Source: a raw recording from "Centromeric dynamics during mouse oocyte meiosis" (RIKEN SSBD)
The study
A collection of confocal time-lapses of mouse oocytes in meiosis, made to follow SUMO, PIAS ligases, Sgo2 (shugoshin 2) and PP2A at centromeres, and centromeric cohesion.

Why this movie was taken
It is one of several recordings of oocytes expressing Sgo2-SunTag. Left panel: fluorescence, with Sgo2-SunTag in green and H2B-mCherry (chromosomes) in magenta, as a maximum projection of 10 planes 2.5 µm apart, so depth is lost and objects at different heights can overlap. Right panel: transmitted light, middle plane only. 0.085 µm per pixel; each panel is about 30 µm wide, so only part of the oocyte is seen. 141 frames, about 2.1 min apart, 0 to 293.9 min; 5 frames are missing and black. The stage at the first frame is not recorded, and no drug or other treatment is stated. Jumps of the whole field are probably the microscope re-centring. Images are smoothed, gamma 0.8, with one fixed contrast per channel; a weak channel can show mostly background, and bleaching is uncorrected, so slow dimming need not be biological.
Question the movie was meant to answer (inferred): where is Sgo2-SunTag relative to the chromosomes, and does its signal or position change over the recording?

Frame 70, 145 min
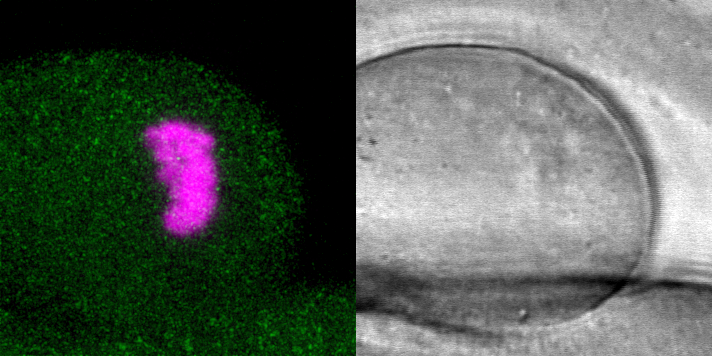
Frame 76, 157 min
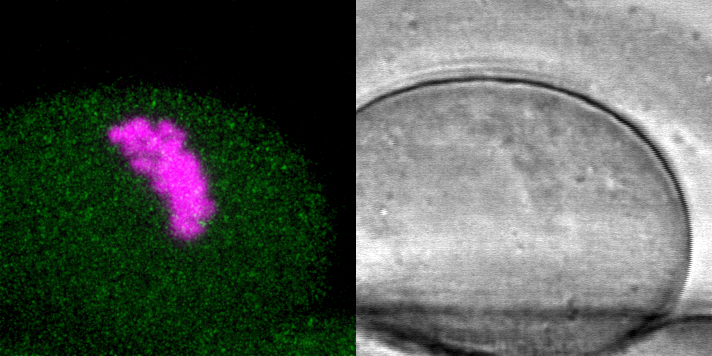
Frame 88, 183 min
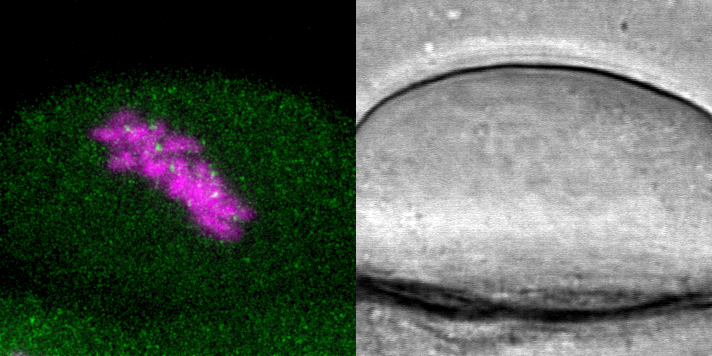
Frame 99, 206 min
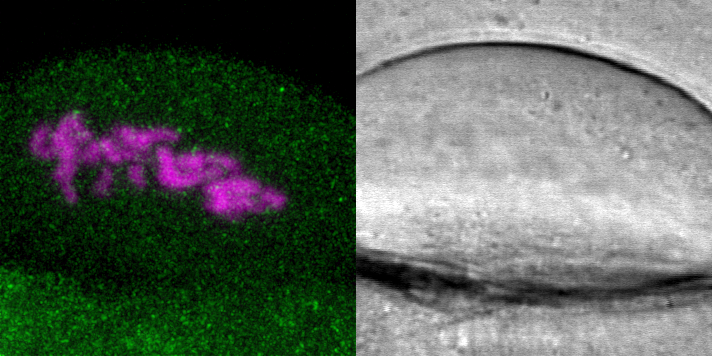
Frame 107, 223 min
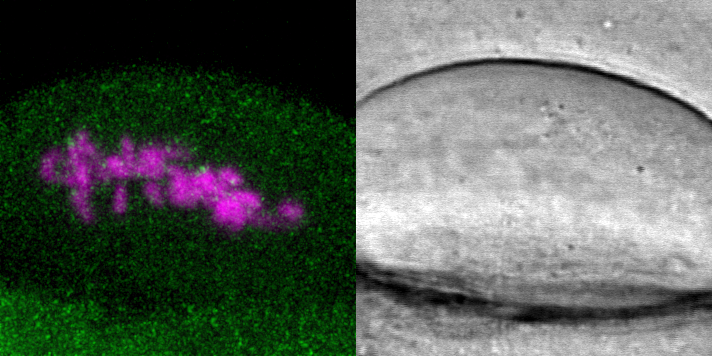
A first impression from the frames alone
Sgo2 return and chromosome individualisation begin together, as if one switch drove both. Seen: from about 84 to 160 min the polar body's chromosomes form one compact mass with no convincing Sgo2-SunTag foci. At about 165-185 min foci appear on the chromatin, and in the same interval the smooth band becomes lobed and then resolves into separate clumps and rods. Known from other work: low Cdk1 activity at M-phase exit favours chromosome clustering (for example through Ki-67), and M-phase kinases recruit shugoshin. Inference: one rise in Cdk1 activity in the polar body could both un-cluster the chromosomes and rebuild the Sgo2 site. The long compact phase would then be an interkinesis-like state, and the spreading need not come from a failing spindle. Timing in one cell cannot establish this.

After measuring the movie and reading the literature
Polar body chromosomes mimic entry into meiosis II
In one mouse polar body, clumped chromosomes came apart at about the time the protector protein Sgo2 returned, as also happened in the eggs of three other movies; whether one switch drives both was not tested, and in this polar body Sgo2 later vanished while the chromosomes stayed apart.

First, what was not tested: no movie carries a kinase, spindle or nuclear-envelope reporter, and none was perturbed, so the proposed Cdk1 switch itself is untested.

What is seen. After anaphase I at about 61 min, the polar body's chromosomes in L18 draw into a compact plate. Until about 155 min Sgo2 foci on it are no commoner than chance (1.91 per frame, 1.74 expected). Foci cross threshold at 166-170 min; H2B density starts to fall at 168 and area to rise at 178 min, and the plate resolves into lobes and rods. The first reader's observation is right. Normal-strength foci injected into the plate are recovered, though foci at 0.3 of normal strength would be missed.

What it is. In 3 of 3 other movies the egg's chromosomes do the same, with Sgo2 returning 80-87 min after anaphase I. This is the known meiosis I-to-II transition: Sgo2 is displaced at meiosis I exit and recruited again into metaphase II (PMC12436617). The L18 polar body appears to run the same programme about 20 min later. That is one polar body; onset was out of field in L6 and L24, and L21's was not measured.

Does one switch drive both? The events lie near each other in 4 of 4 masses, which suits a common trigger, and CDK1 control of clustering is known in mitosis (PMC8786303). Simultaneity is not shown. By area, chromatin leads foci by 21 min in L21 and 15 min in L24, yet trails by 13 min in L18. By outline roughness, chromatin leads or ties in 4 of 4. The order thus depends on the measure, and weak early foci could be undetected. Maximum projection and plate rotation can move chromatin onsets further.

Two things strain a single switch, neither decisively. In L18 the Sgo2 return is transient: contrast is near baseline from about 206 min while rods stay apart to 294 min. Decline of the polar body could explain this. In the L6 polar body, foci sit on an apparently compact mass from 233 to about 250 min, before clear separation at 258-271 min; but that mass is saturated and partly blurred, so projection could hide earlier separation. L24's polar body has weak, fading foci beside separate rods, which later gather again.

Conclusion: a real observation, mostly ordinary cell-cycle behaviour. What is left as new is small: a polar body filmed reloading Sgo2 and then losing it. The source paper could not be found or read.

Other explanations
1. One upstream rise (Cdk1), different thresholds or local needs such as Bub1: about 65%, compatible with the best explanation. Fits loose coupling in 4 of 4 masses; untested.
2. Independent processes that fall near each other: about 15%. For: Sgo2 lost while chromosomes stay apart (L18). Against: onsets near each other in 4 of 4.
3. Foci present throughout but hidden by compaction: about 8% for normal-strength foci (injected ones recovered in all four movies). Weak early foci not excluded.
4. Noise, mCherry bleed-through, focus change: <3%. Foci exceed matched cytoplasm about 4-fold, and the compact, brightest H2B shows none.
5. Projection or rotation: maximum projection hides separation in depth and changes area when the plate turns. It may shift chromatin onset times by many minutes; it cannot make the separate rods. It could produce the apparent Sgo2-on-compact state in the L6 polar body, which is also saturated and blurred.
6. Microtubule forces or a failing spindle spread the chromosomes: not excluded (no tubulin).
7. Bleaching explains late Sgo2 loss: unlikely; cytoplasm falls only about 24-25 to 21 while foci vanish. Polar-body decline is more plausible (L24 cytoplasm about 17 to 7-9).

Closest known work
Nearest, opened (passages): PMC12436617. States that most endogenous Sgo2 is displaced from pericentromeres at meiosis I exit and recruited again at high levels into metaphase II. Same: loss and return. What is left: seeing the return live in a polar body (L18), its timing beside chromosome separation, and its later loss there.
PMC8786303 (opened, passages): Ki-67 review; individualisation at entry, clustering at exit, CDK1 inhibition induces clustering. Same logic, but mitosis and no shugoshin in the passages read.
PMC8013787, PMC8629431 (abstracts only): cohesin protection across meiosis I-II.
PMC5457479 (abstract only): Cdk activity moderated by APC/C-Cdh1 affects Sgo2 on arms in meiosis I.
PMC5612927 (abstract only): Bub1 and Mps1 kinase activity required for Sgo2 localisation in meiosis I.
No paper on Sgo2 return in first polar bodies was found, by title and abstract search only.

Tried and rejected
- Normal-strength foci masked by compaction: rejected, after an insensitive first injection.
- Bleaching as cause of Sgo2 loss: cytoplasm changes too little.
- A firm order of onsets: dropped; it changes with the measure. L18 roughness hinge 144-181 min by window, L24 roughness 87-100.
- L6 polar body as strong proof of uncoupling: dropped. Contrast 3.7-5.8 at 233-250 min with area 59-61 µm² and solidity 0.88-0.90, but 43-50% of its H2B pixels are saturated in those frames, it is slightly lobed and blurred in frames 112-120, and roughness already rises from 250 min.
- 'L24 polar body never re-clusters': dropped; its rods gather again in frames 120-141.
- Onset in L6 and L24 polar bodies: out of field. L21 polar body: partly in field, out of focus, not measured.
- Source paper search failed.

